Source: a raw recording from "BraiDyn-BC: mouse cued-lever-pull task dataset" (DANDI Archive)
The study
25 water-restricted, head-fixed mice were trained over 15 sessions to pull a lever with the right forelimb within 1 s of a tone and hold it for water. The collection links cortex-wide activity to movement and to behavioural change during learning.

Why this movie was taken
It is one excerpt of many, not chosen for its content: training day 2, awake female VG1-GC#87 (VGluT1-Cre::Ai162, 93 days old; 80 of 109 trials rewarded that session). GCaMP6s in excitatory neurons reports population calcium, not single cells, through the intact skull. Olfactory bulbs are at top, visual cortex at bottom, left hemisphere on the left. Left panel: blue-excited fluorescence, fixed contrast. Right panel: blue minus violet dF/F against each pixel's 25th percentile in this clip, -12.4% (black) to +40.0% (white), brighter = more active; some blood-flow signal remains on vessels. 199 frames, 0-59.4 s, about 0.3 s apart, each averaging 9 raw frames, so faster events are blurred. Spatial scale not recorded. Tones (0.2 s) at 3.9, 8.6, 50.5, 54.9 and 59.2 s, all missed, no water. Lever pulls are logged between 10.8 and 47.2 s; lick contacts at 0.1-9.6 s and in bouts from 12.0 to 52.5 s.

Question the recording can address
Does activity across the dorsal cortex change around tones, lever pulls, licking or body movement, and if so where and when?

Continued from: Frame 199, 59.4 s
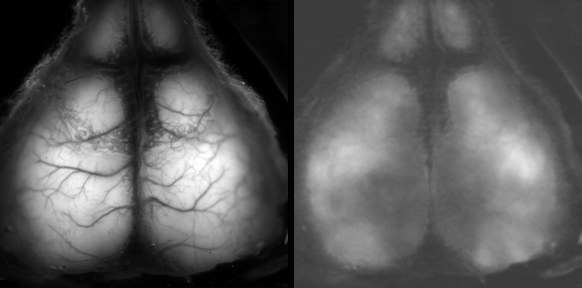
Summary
The dorsal cortex works as a set of linked sensory, motor and association maps. Excitatory firing in each map loads GCaMP6s with calcium, and callosal and arousal inputs probably keep the hemispheres broadly in step. The cortex began active, strongest in medial parietal cortex, posterolateral bands and olfactory bulbs (0.0 s), and then quietened.

From about 10 to 46 s it swung between activation and troughs below baseline (10.5, 16.5, 24.3, 30.0, 36.3, 39.0, 45.0 s). The deep troughs from 16.5 s on fell in pauses, 1-2 s after a pull ended, and the next rebound came within about 0.4 s of the next self-started pull and lick bout (18.0, 24.9, 30.8, 36.7, 39.1, 41.6, 45.7 s). Medial frontal and posteromedial cortex usually led, limb cortex followed, and bilateral limb-parietal episodes (15.0, 27.9, 34.5, 42.6 s) filled in during pulling. Sub-second reversals suggest firing switching on and off, with residual blood signal deepening some lows.

From 46.5 s the cortex stayed at a mean of about 16%, against 1% from 10 to 46 s, with frontal-orofacial cortex leading at 50.4 s, lateral sensory cortex at 54.0 s, and a weak medial parietal core at 59.4 s.

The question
Yes for movement, weakly for tones. Pulls: the cortical mean rises by about 7 percentage points on average at the start of a pull bout, far above chance shifts of the same times; this mouse on training day 12 and another mouse show the same. The change is mostly bilateral: a left forelimb focus at 12.0-12.3 s fits the right limb, but later pulls favour the right hemisphere or neither. Activity can fade while pulling and licking continue (18.9-20.4 s), so onset matters most. Licking usually starts with pulling, so the two cannot be separated here; frontal-orofacial activity at 48-51 s had no lick contacts. Body movement: load and cortical mean vary together (r = 0.62 over thirty 2 s bins; 0.78 from 10 to 46 s). In other work, fidgeting is a prime driver of spontaneous cortical fluctuations in awake mice (PMC8802326). Tones: nothing follows 3.9 s; small or regional rises follow 8.6 s (broad), 50.5 s (posteromedial) and 54.9 s (frontal, starting just before it), but they differ and similar rises occur without tones. The 59.2 s tone is too late to judge.

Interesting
1. The limb-somatosensory core is late at the start of pull bouts (18.0, 24.9, 30.9, 36.9, 45.6 s), although the limb is about to move. Feedback may arrive late, or the areas about to move may be held down; in other work motor cortex was inhibited for seconds before self-initiated pulls (PMC9671502). Uncorrected blood inflow remains possible. The pattern is repeatable, its cause uncertain. Test it with paw video, vessel-aware blood correction and electrodes in limb cortex.

2. The olfactory bulbs follow the cortex loosely and late: from 10 to 46 s they match best about 0.6 s behind it (r = 0.58), and they are low during several rebounds (30.9, 36.9, 45.3 s). Sniffing after movement onset could set this lag. Record respiration and deliver controlled odours.

3. The sustained high state after 46.5 s has almost no pulls and few licks, yet the load sensor stays high to about 56 s. Restless movement or arousal, not the lever action, probably maintains it. One transition is weak evidence, and "below baseline" is relative to this clip. Compare pupil size, face motion and body video across sessions.

